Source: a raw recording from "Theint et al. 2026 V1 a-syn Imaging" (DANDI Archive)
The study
Lewy body dementias involve alpha-synuclein aggregates in cortical neurons and impaired visual perception. The authors injected primary visual cortex (V1) of Thy1-jRGECO1a mice with alpha-synuclein pre-formed fibrils, which seed aggregates, or a control solution, and imaged the awake mice through a cranial window over the following months.

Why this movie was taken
It is one of many recordings made to compare spontaneous and visually evoked activity. Mouse 899, awake and head-fixed, faces a black screen 6 months after injection; the file does not say which injection. Two-photon imaging of upper-layer V1 shows jRGECO1a, a red calcium indicator that brightens in neurons and their processes when they fire; it does not report aggregates. Left: fluorescence. Right: dF/F of the same field against each pixel's 30th percentile, black 0% to white +60%; faint flickering grain is photon noise. Pixels are 1.1 µm. The clip is a 59.6 s excerpt, 150 frames, 0.4 s apart, each averaging four raw frames (10 Hz), so fast events are blurred. Frames are rigidly aligned and smoothed; motion in depth and bleaching are uncorrected. Nobody chose the clip for its content; it may be uneventful.

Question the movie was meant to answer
What spontaneous activity, if any, do neurons and their processes in this field show without a patterned visual stimulus, and where and when?

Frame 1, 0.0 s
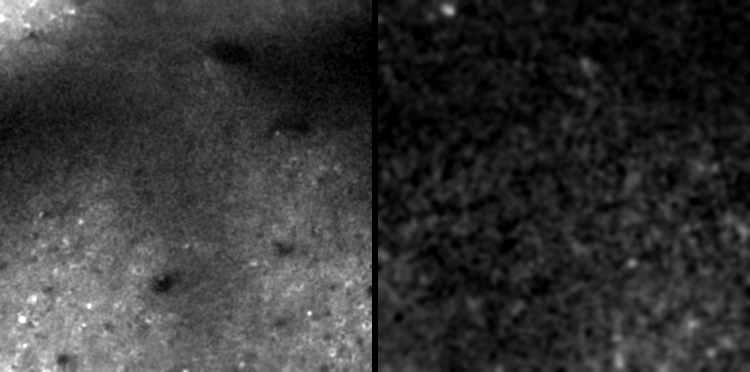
The tissue is upper-layer primary visual cortex in an awake mouse, where excitatory pyramidal neurons sit in a dense felt of dendrites and axons (neuropil). Thy1 drives jRGECO1a mainly in such projection neurons. When a neuron spikes, voltage-gated channels admit calcium and the indicator brightens within tens of milliseconds; in four Thy1-jRGECO1a lines the signal after a visual response halved in only 0.11-0.18 s (PMC6181368), so each 0.4 s frame blends several spikes and a brief burst can be nearly over one frame later. Many cells here are small rings, as expected of an indicator with a nuclear export signal; a few spots are compact and bright, which may be strongly expressing cells, processes, or indicator stored in lysosomes, a known habit of jRGECO1a (PMC4846379). Blood carries no indicator, so the dark holes are probably vessels cut across, and the broad dark band is probably the shadow of a surface vessel, where activity will be noisier.

With only a black screen, any firing must come from recurrent, thalamic or arousal-related drive. The recording asks how sparse or synchronous that firing is; the injection is unknown, so it cannot be tied to pathology.

At this moment a few single cells are active. One soma-sized spot beyond the vessel shadow stands about 40% above its baseline, and three or four weaker spots in the cell-rich region stand clear of the noise, probably cells or processes that have just fired. The surrounding neuropil is only slightly raised.

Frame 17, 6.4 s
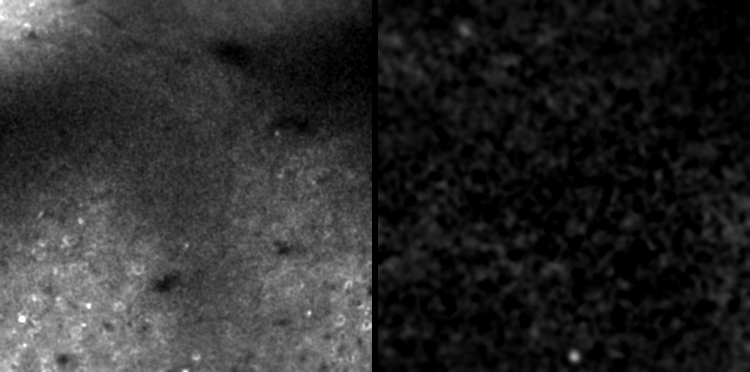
Individual neurons fire at different times and for different lengths, so somatic activity over these seconds is sparse rather than synchronous. A soma at the far side of the cell-rich region is already bright at 0.4 s, stands about 54% above its resting level at 0.8 s and falls through 33%, 19% and 12% by 2.0 s. That graded fall fits a burst followed by calcium extrusion and unbinding from jRGECO1a. Another soma, across the field, rises to 35% at 3.2 s and is near baseline by 4.0 s. A third, a ring-shaped soma near the edge of the field, rises to about 30% at 2.0 s, weakens, then stays 30-50% up from 4.8 to 6.4 s, so it fires in a long or repeated bout. Small spots beyond the vessel shadow last one frame and are less certain.

The diffuse neuropil signal falls to about 9% below baseline by 1.6 s and then partly recovers. The vessel shadow takes part, but dimmed tissue should show the same fractional change as bright tissue, so this does not separate causes. Compact bright bodies keep most of their brightness while the tissue between them dims, which suits a lull in neuropil activity better than a general loss of light. A small movement in depth could contribute.

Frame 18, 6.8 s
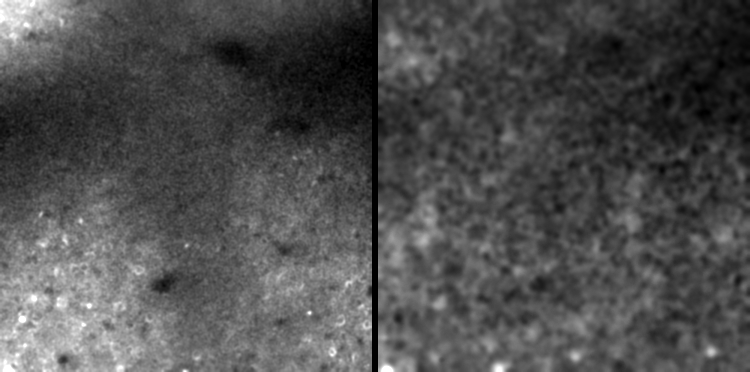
Calcium signal rises across the tissue within a single 0.4 s frame, breaking the sparse pattern seen so far. The rise is diffuse, as if many dendrites and axons in the neuropil were recruited together, and adds about 12-22% to the brightness of every region. The vessel shadow takes part as expected, because absorbing blood above dims resting light and activity light alike. A sudden shared input could do this. An arousal or movement drive is one candidate, though in darkness only about 28% of excitatory V1 neurons respond to locomotion (PMC5030095), and nothing here records behaviour.

Brain movement is the alternative. The small spot bordering the shadow dims for this one frame but stays visible, and somata at the tissue edge look brighter, so a slight shift in depth may contribute. However, compact bright bodies gain far less than the tissue around them and vessel holes keep their contrast, which argues against more light simply reaching the detector. The shared neuropil signal is therefore the better-supported reading.

The ring-shaped cell near the edge falls from about 48% to 29% above its surroundings, consistent with calcium clearing after its long bout.

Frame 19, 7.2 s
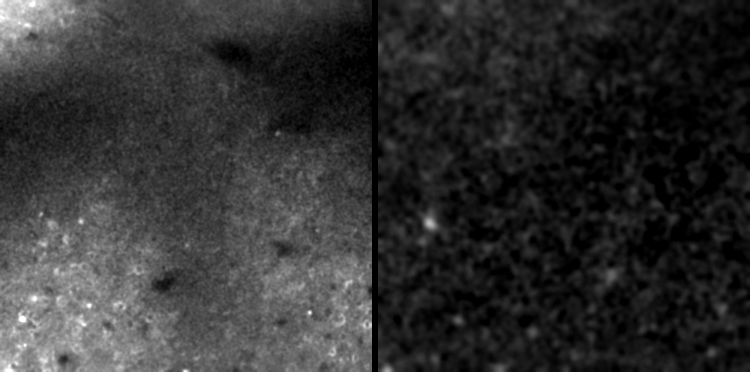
The network is back to sparse activity: the widespread neuropil signal loses most of its rise within 0.4 s. A fall this fast is possible for calcium clearance, because signal in Thy1-jRGECO1a lines halved in 0.11-0.18 s after visual responses (PMC6181368), so the speed by itself does not point to brain movement. A small remainder is left, about 10% beyond and within part of the vessel shadow but only 3-5% in the cell-rich region, as an uneven tail would leave. The small spot bordering the shadow regains its contrast and the edge somata fade, so some movement in depth probably accompanied the event. A brief shared input remains the simpler account of the diffuse part.

Against this falling background, one soma-sized spot at the margin of the cell-rich region stands about 39% above its resting level, and a compact cell brightens there in the fluorescence. That patch was already slightly raised at 6.8 s, so this neuron has probably just fired; a decay over the next frames would support firing. A weaker spot in the dimmer strip between the two cell-rich areas begins to rise, and the ring-shaped cell near the edge is down to 16%.

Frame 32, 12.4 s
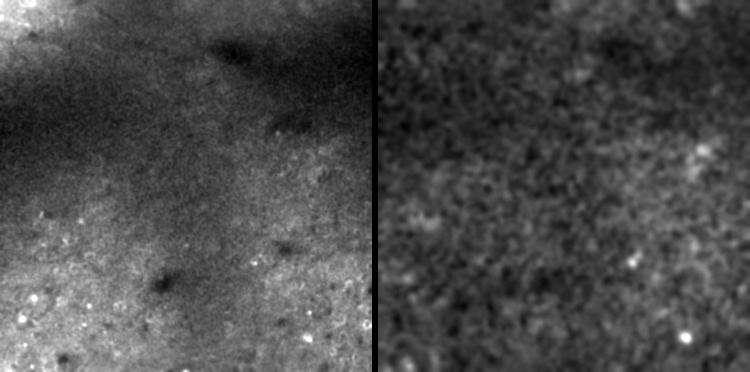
Several neurons fire one after another, and then the neuropil and several separate structures rise together. The soma of 7.2 s drops to about 13% in one frame and is lost by 8.0 s. A soma in the dimmer strip between the cell-rich areas peaks at 52% at 7.6 s and falls to 19% by 8.0 s. The ring-shaped cell near the edge fires again, 33-44% up from 8.0 to 8.8 s, then falls to 12% at 9.2 s. Each declines while its surroundings are steady or rising, as calcium clearance would predict.

The diffuse signal is modestly raised from about 8.8 s and jumps at 12.4 s. The jump is lopsided: 20% or more across the far cell-rich area and the deepest shadow next to it, but only about 10% beyond the shadow. In that same cell-rich area a compact soma, slightly raised at 12.0 s, stands 55% above its resting level. A smaller structure reaches 41% and a looser patch nearer the shadow 33%. The two compact ones are new bright bodies in the fluorescence, so they have probably just fired.

A shared input weighted toward that side could recruit both somata and neuropil. A tilt or shift of the brain could also be lopsided, so decay with steady anatomy would support firing.

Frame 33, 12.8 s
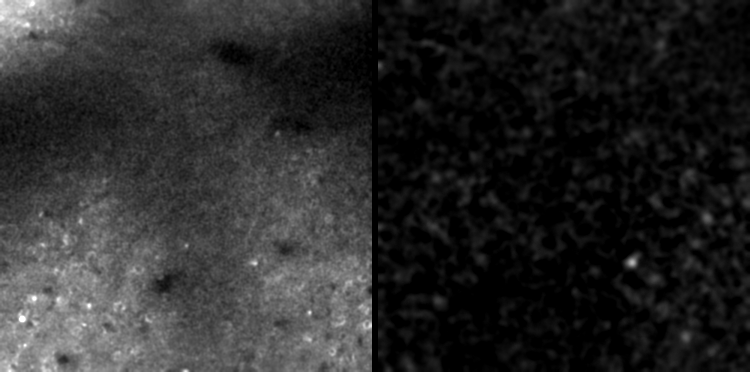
The shared signal ends within one 0.4 s frame, but the neurons that rose with it do not all end with it. The tissue falls from about 10-26% above baseline to 6% or less. This is fast, yet within reach of calcium clearance for this indicator, so it does not by itself show that the brain moved. Landmarks are little changed: vessel holes keep their contrast and the spot bordering the shadow stays visible.

The strongest soma drops from 55% to 22% above its resting level and a dimmer body remains visible at its site. Losing about three-fifths in one frame matches the isolated soma of 7.2 s, so a brief burst remains the likely reading, although passing through focus cannot be ruled out.

The smaller structure nearer the centre of the field behaves differently. It strengthens slightly, from 41% to about 52%, with a short extension to one side, while its surroundings fall. That is the best current candidate for continued firing, in a small soma or a process. The looser patch nearer the shadow is halved, and another soma in the same area rises to about 24%, so activity there outlasts the diffuse event.

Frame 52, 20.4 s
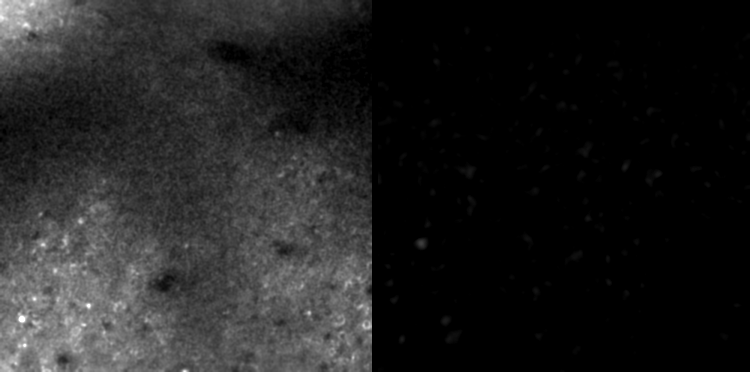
Neurons again fire singly and at different times, and one gives a long, well-resolved event. The small structure active at 12.8 s declines through 27% and 18% and is lost by 14.0 s, a graded fall that fits calcium clearance. The strong soma of 12.4 s lingers at 10-20% over the same second, which supports firing there too.

A soma in the cell-rich region rises at 14.4-14.8 s. The soma at the upper margin that was active at 3.2 s rises again at 15.2-15.6 s and is lost by 16.0 s. A ring-shaped cell beside a vessel hole is raised from 16.0 to 17.2 s.

The strongest event is beyond the vessel shadow. A compact, elongated structure jumps to about 60% at 16.4 s, stays 43-52% up until 17.6 s, and fades through 27% at 18.0 s. It holds this while the surrounding neuropil returns to baseline, so sustained firing followed by clearance fits better than focus.

From 18.0 to 20.4 s the diffuse signal mostly lies a little below baseline. This could be a lull in neuropil activity, since baseline itself includes ongoing activity. No soma stands clear of noise at 20.4 s, though weak firing could be missed.

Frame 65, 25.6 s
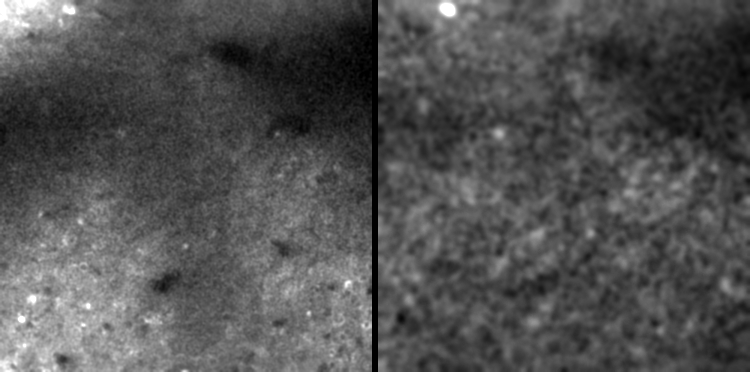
Single neurons keep firing in turn, and then the neuropil rises across the whole field at 25.6 s. The ring-shaped cell beside a vessel hole is active at 20.8-21.6 s, outlasting a diffuse rise that reverses from about 9% above to 7% below baseline at 21.6 s. A compact structure near the field's edge rises at 22.4 s and stays about 20% up until 24.4 s. Another soma near a vessel appears only at 24.8 s.

Beyond the vessel shadow two neighbours alternate. One compact soma is raised at 23.6-24.0 s and quiet by 24.4 s; the elongated structure beside it rises at 24.8-25.2 s; then the first returns at 52% at 25.6 s while the second is nearly silent. Alternation within about 15 µm argues for separate firing cells more than for a rigid change of depth.

The diffuse rise at 25.6 s reaches about 25% beyond the shadow and 17-18% in the cell-rich region, and a spot inside the shadow rises by nearly 40%. Compact bright bodies brighten less than the tissue around them and vessel holes keep their contrast. A shared neuropil input strongest on that side is therefore plausible; brain movement may add to it.

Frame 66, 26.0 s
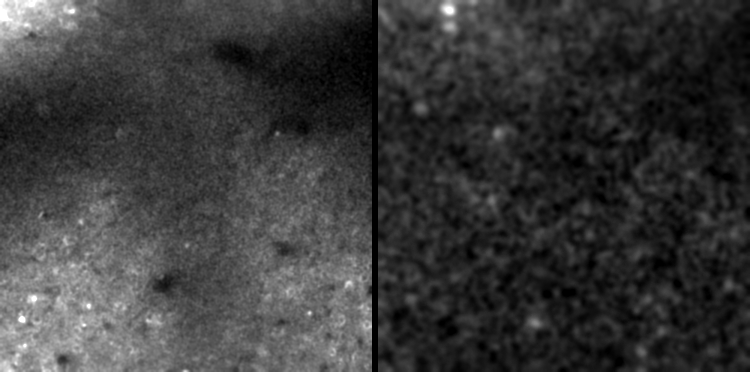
The broad calcium signal subsides unevenly, while several local signals outlast it. Cell-rich tissue halves within 0.4 s, from 17-18% to 7-8%, but tissue beyond the vessel shadow is still about 17% up. A fall of this size is compatible with this indicator's clearance, so a brief shared neuropil input need not be rejected. Slight movement remains possible.

The compact soma beyond the shadow is still about 43% above its resting level, down from 52%, and its body remains visible in the fluorescence. That graded decline makes firing likely. A second spot appears right beside it at about 20%, either a neighbour or a process becoming active.

In the cell-rich region, a spot over a pair of ring-shaped somata grows from 17% to 26% while its surroundings drop, a good candidate for a genuine transient. Inside the shadow, the spot that rose at 25.6 s also persists, at 31% after 39%. Absorption by the vessel makes it noisier, but two frames of gradual change fit firing there too.

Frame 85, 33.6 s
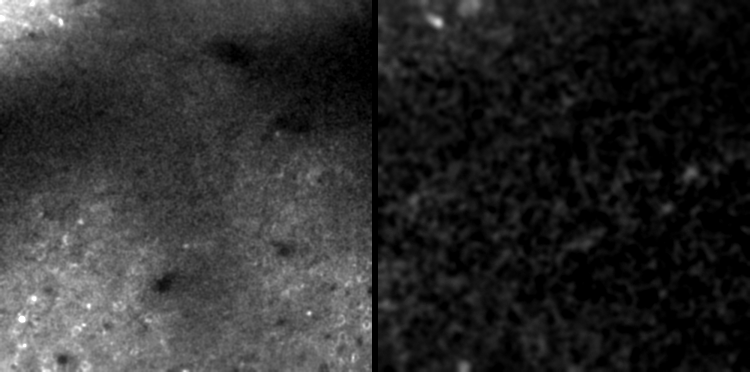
Neurons beyond the vessel shadow fire in repeated bouts while others contribute single bursts. The compact soma there falls to 32% at 26.4 s, rises again to 58% at 26.8 s, then drops to 17% and is lost by 28.4 s. This second peak comes during only a small diffuse rise, so it is better explained by another burst. Its neighbour peaks separately, at 27.2 s. The signal over the paired ring-shaped somata and the spot within the shadow both fade over about a second after 26.0 s, as calcium clearance predicts.

In the cell-rich region, the soma that was active at 14.8 s fires again at 27.2-27.6 s. Several small spots rise at 28.4 s, and one of them again at 30.8-31.2 s. A compact structure near the field's edge stays raised from 28.8 to 30.8 s.

The elongated structure beyond the shadow, active for over a second from 16.4 s, rises again to 45% at 29.2 s with neighbouring frames graded. At 33.6 s it is back at 43%. Recurrence at one site with intermediate values fits a neuron or process that fires in bouts, although refocusing is not excluded for the single frame at 33.6 s. The diffuse field dips about 10% below baseline at 28.0 s and recovers within a frame.

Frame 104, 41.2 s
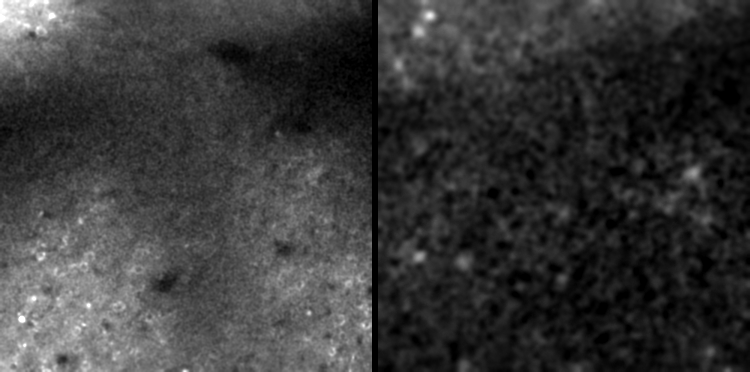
After several quiet seconds, somata beyond the vessel shadow fire in quick succession as the neuropil around them rises, the most local group event so far. From 34.4 to 39.6 s the diffuse signal stays within about 5% of baseline. One soma rises to 41% at 36.8 s. A soma-sized spot at the shadow-side margin of the cell-rich region is weakly raised at 35.6-36.0 s and clear at 38.8 s, with a weaker neighbour, then fades to about 10% by 40.0 s.

Beyond the shadow, one cell reaches 54% at 40.0 s and halves by 40.4 s. Two neighbours then brighten at 40.8 s and remain about 26% up at 41.2 s. A separate soma in the cell-rich region peaks at 62% at 40.8 s and falls to 30%.

The diffuse rise begins across one side of the field at 40.4 s and lasts beyond the shadow, holding near 20% through 41.2 s while cell-rich tissue is only 5-7% up. This spatial restriction, the staggered somata and their graded falls favour local recruitment of neurons and neuropil. The small spot bordering the shadow stays visible, so there is no clear sign of a large focal shift, although a tilt of the brain could make part of the rise uneven.

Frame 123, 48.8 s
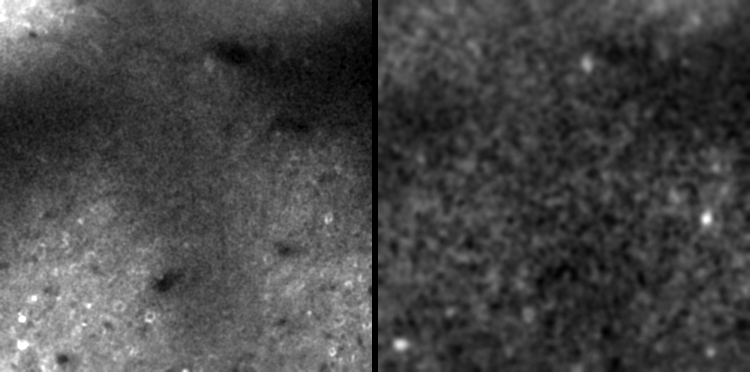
The group event beyond the vessel shadow fades, and a wider cluster of neurons follows in the cell-rich tissue. The diffuse signal beyond the shadow falls from 20% to 11% at 41.6 s and below baseline at 42.0 s, and the somata active with it decline over the same frames, as clearance would predict. A soma in the cell-rich region then jumps to 38% at 43.6 s and stays 25% up at 44.4 s.

At 44.8-45.2 s more small sites rise together than in any frame before. A soma at the far edge leads, at 57% then 25%, and at least six others stay raised through both frames while the diffuse signal falls. Far more sites brighten than dim, which favours coordinated firing, but the anatomy matches its average least well here, so movement may contribute. Thin line-like signals could be dendrites; they do not persist. Another soma is active from 45.6 to 46.8 s. The far-edge signal of 46.4-46.8 s is a neighbour about 10 µm away and peaks later, at 46.8 s.

At 48.8 s a broad rise returns, with a ring-shaped soma at 48% and a spot beside a vessel. The distant compact cell was already brightening at 48.4 s. The spot bordering the shadow is weak but visible.

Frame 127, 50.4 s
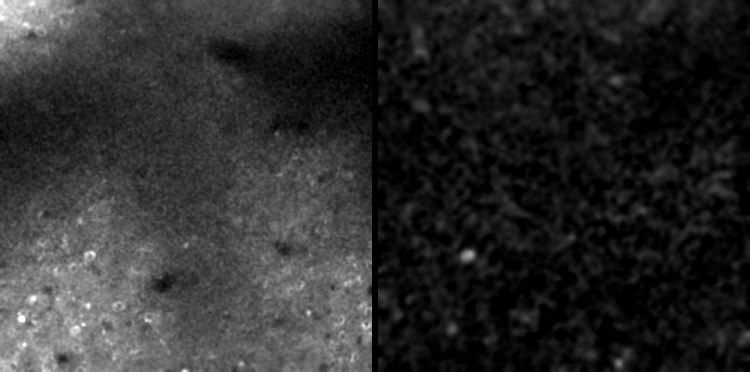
Several neurons in the cell-rich tissue fire within a second of each other, with separate time courses. The ring-shaped soma bright at 48.8 s stays 33-35% above its resting level through 49.6 s, then fades through 15% to 8% at 50.4 s. That is a sustained burst followed by calcium clearance, and it runs through both a fall and a new rise of the diffuse signal. The ring-shaped soma next to a vessel hole jumps from 15% to 36% at 49.2 s and is back at its earlier 15% by 49.6 s, a briefer burst.

Another ring-shaped soma reaches 45% at 49.2 s, drops to 11-14% for two frames, and returns at 40% over a sharp ring at 50.4 s. Its ring remains visible in between, so it has probably fired twice rather than slipped out of focus and back.

The distant compact cell, already raised at 48.4 s, is down to 7% at 49.2 s; a short burst or refocusing could explain it. The diffuse signal rises again to 11-17% at 49.6 s and by 50.4 s is only a few percent above baseline, so the network is quieter rather than silent. A spot within the shadow is raised for two frames, at 49.6-50.0 s.

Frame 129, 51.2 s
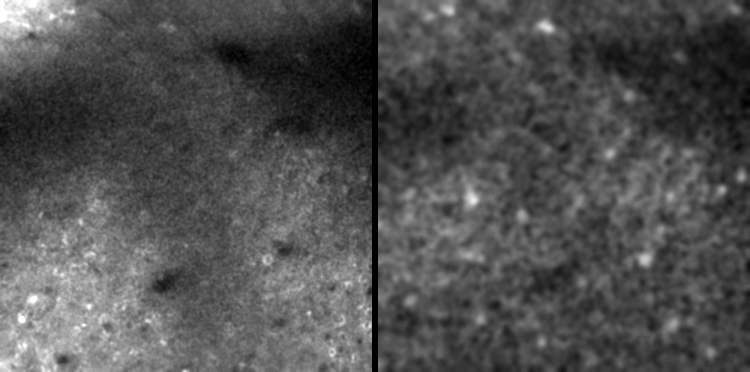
The neuropil signal climbs in two steps across the whole field while individual neurons continue on their own schedules. It reaches about 8-13% at 50.8 s and 17-21% at 51.2 s, in the vessel shadow as well as outside it, which is what a shared input to dendrites and axons would give. Compact bright bodies brighten less than the tissue around them, vessel holes keep their contrast and the small spot bordering the shadow stays visible, so a large focal shift is not evident. Some movement in depth cannot be excluded, and a mouse movement could produce both the input and a shift.

The neuron that reappeared at 50.4 s is still about 36% above its resting level at 50.8 s, with a sharp ring. At 51.2 s it has dropped to 19% and a dim ring remains, so its calcium is decaying in view rather than leaving focus.

A different ring-shaped soma, near another vessel hole, rises to 20% at 50.8 s and 29% at 51.2 s, beginning before the largest field change. It is probably firing. Beyond the shadow, a spot rises sharply at 51.2 s and a previously active soma returns more weakly; firing and refocusing cannot yet be separated for these.

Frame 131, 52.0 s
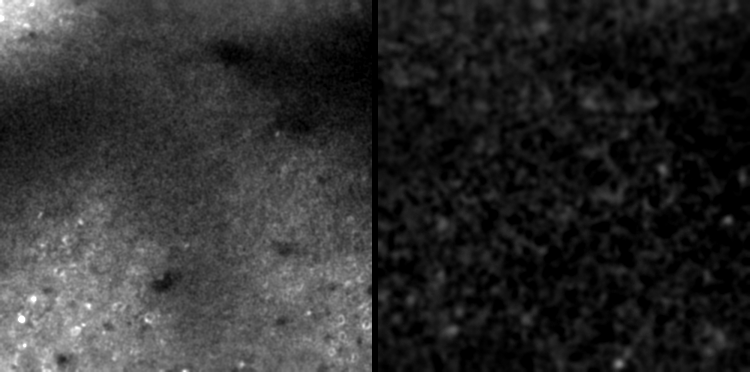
The shared neuropil signal subsides in two steps, from 17-21% to about 9-15% at 51.6 s and 2-7% at 52.0 s. This graded fall over 0.8 s is what calcium clearance after a shared input would leave, and is slower than the falls after 6.8 and 12.4 s. A contribution from brain movement remains possible.

Individual neurons fade with their own time courses. The ring-shaped soma near the vessel hole is down to 11% at 51.6 s and lost at 52.0 s, and the twice-active soma continues to fall through 12% to 8%. The spot beyond the shadow declines over the same frames. These gradual declines support firing.

Others peak late. Two small structures at the far edge of the cell-rich region reach about 51% and 36% at 51.6 s while their surroundings fall, and remain 25-28% up at 52.0 s. The ring-shaped soma that fired at 49.2 s rises again slightly, to 19% and then 14%, over a ring that is still visible. A compact structure near the field's margin is about 30% up at 52.0 s, but it was equally raised at 50.0-50.4 s, so it is recurrently active or moving in focus rather than newly arrived.

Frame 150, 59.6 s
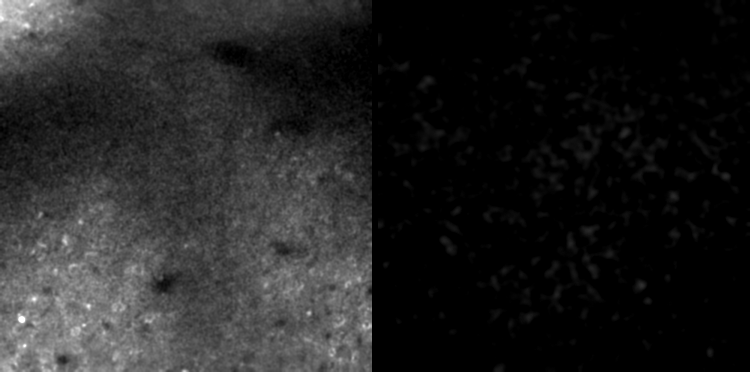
One neuron gives the clip's clearest evidence of spontaneous firing. In the cell-rich region, a ring-shaped soma quiet at 56.0 s brightens slightly at 56.4 s, reaches about 38% at 56.8 s and then the top of the display range from 57.2 to 58.0 s. It is still strong at 58.8 s and nearly back to rest at 59.6 s. A nearby bright cell stays visible throughout and the soma's faint ring remains, so refocusing is a poor explanation. The plateau of more than a second means continued firing, with clearance mainly in the last second.

Others fire at different times. A ring-shaped soma is active at 53.2-53.6 s. A small structure at the field's edge is raised at 52.8-53.2 s and peaks twice, at 54.4 and 55.2 s, before fading by 56.0 s. Two further somata, one a clear ring, rise at 56.0 and 56.4 s and each leaves a tail of about a second.

The diffuse rise at 53.6-54.4 s coincides with several small sites brightening, but one compact bright body dims sharply at 54.0 s, so movement probably contributes. The field then drifts below baseline by 59.2 s, a neuropil lull rather than proof of silence. Overall, somatic firing is sparse and mostly staggered, beside fluctuations shared by the neuropil.

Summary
Upper-layer pyramidal neurons admit calcium when they spike, and jRGECO1a reports it. Spontaneous somatic activity was sparse and mostly staggered: 46 local rises lasting at least two frames appeared at 35 sites in one minute, and the same test found no equivalent local dips. The best was a soma in the cell-rich region, active from 56.8 to 58.8 s and nearly back to rest by 59.6 s. A ring-shaped soma near the field's edge fired at about 2 s and in a long bout from 4.8 to 8.8 s; an elongated structure beyond the vessel shadow stayed active from 16.4 to 18.0 s; its neighbour fired twice between 25.6 and 27.2 s. Somata sometimes clustered, as at 40.0-41.2 s beyond the shadow and 44.8-45.2 s in the cell-rich tissue. Alongside this, diffuse signal swung by about -10% to +25%, with peaks at 6.8, 12.4, 25.6, 48.8 and 51.2 s. These swings are probably at least partly shared neuropil activity, because compact bright bodies did not brighten with them while the tissue around vessel holes did. They need not be movement because they end fast: signal in Thy1-jRGECO1a lines halved in 0.11-0.18 s after visual responses (PMC6181368).

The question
Without a patterned stimulus, single neurons fire briefly and mostly at different times, on both sides of the vessel shadow. The frames at 56.4-59.6, 16.4-18.0, 48.8-50.4 and 4.8-8.8 s show this best, since rises last several frames while the surroundings change differently. Soma-sized signals are also fairly robust to shifts of a few micrometres (PMC7318612). The neuropil probably takes part in shared swings, and at 40.4-41.2 s in one confined mainly to tissue beyond the shadow. Small movements in depth remain possible, most clearly at 6.8 and 54.0 s. Individual dendrites and axons are unresolved. Spike rates and cause cannot be read, as behaviour was not recorded here. With the injection unknown, nothing bears on alpha-synuclein.

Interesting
1. A few sites recur. One soma beyond the shadow is up at 0.0, 24.0, 25.6-27.2, 43.6 and 48.0 s; the elongated structure beside it at 16.4-18.0, 25.2, 28.8-29.6 and 33.6 s, and the two alternate. A small active subset may supply much of the spontaneous firing. Confidence: fairly high for recurrence, moderate for firing. Test: longer volumetric imaging with a calcium-insensitive second fluorophore.

2. Field-wide swings are nearly uniform, including under the shadow, where absorption should leave fractional change intact. Compact bodies' excess brightness stays almost constant while diffuse signal varies by about 10% either way. Changing laser power or blood absorption should scale both. Similar swings occur in another recording of this mouse and in two other mice, where compact bodies scale partly. Confidence: moderate for neuropil input, with some movement. Test: record running, pupil and vessel diameter with depth-corrected imaging.

3. Some compact bodies stay bright in nearly every frame, unlike neighbouring rings. They could be strongly expressing cells, but jRGECO1a also accumulates in lysosomes, giving bright, less responsive spots (PMC4846379). Confidence: low. Test: image them at higher resolution, then stain for LAMP-1 and phosphorylated alpha-synuclein.

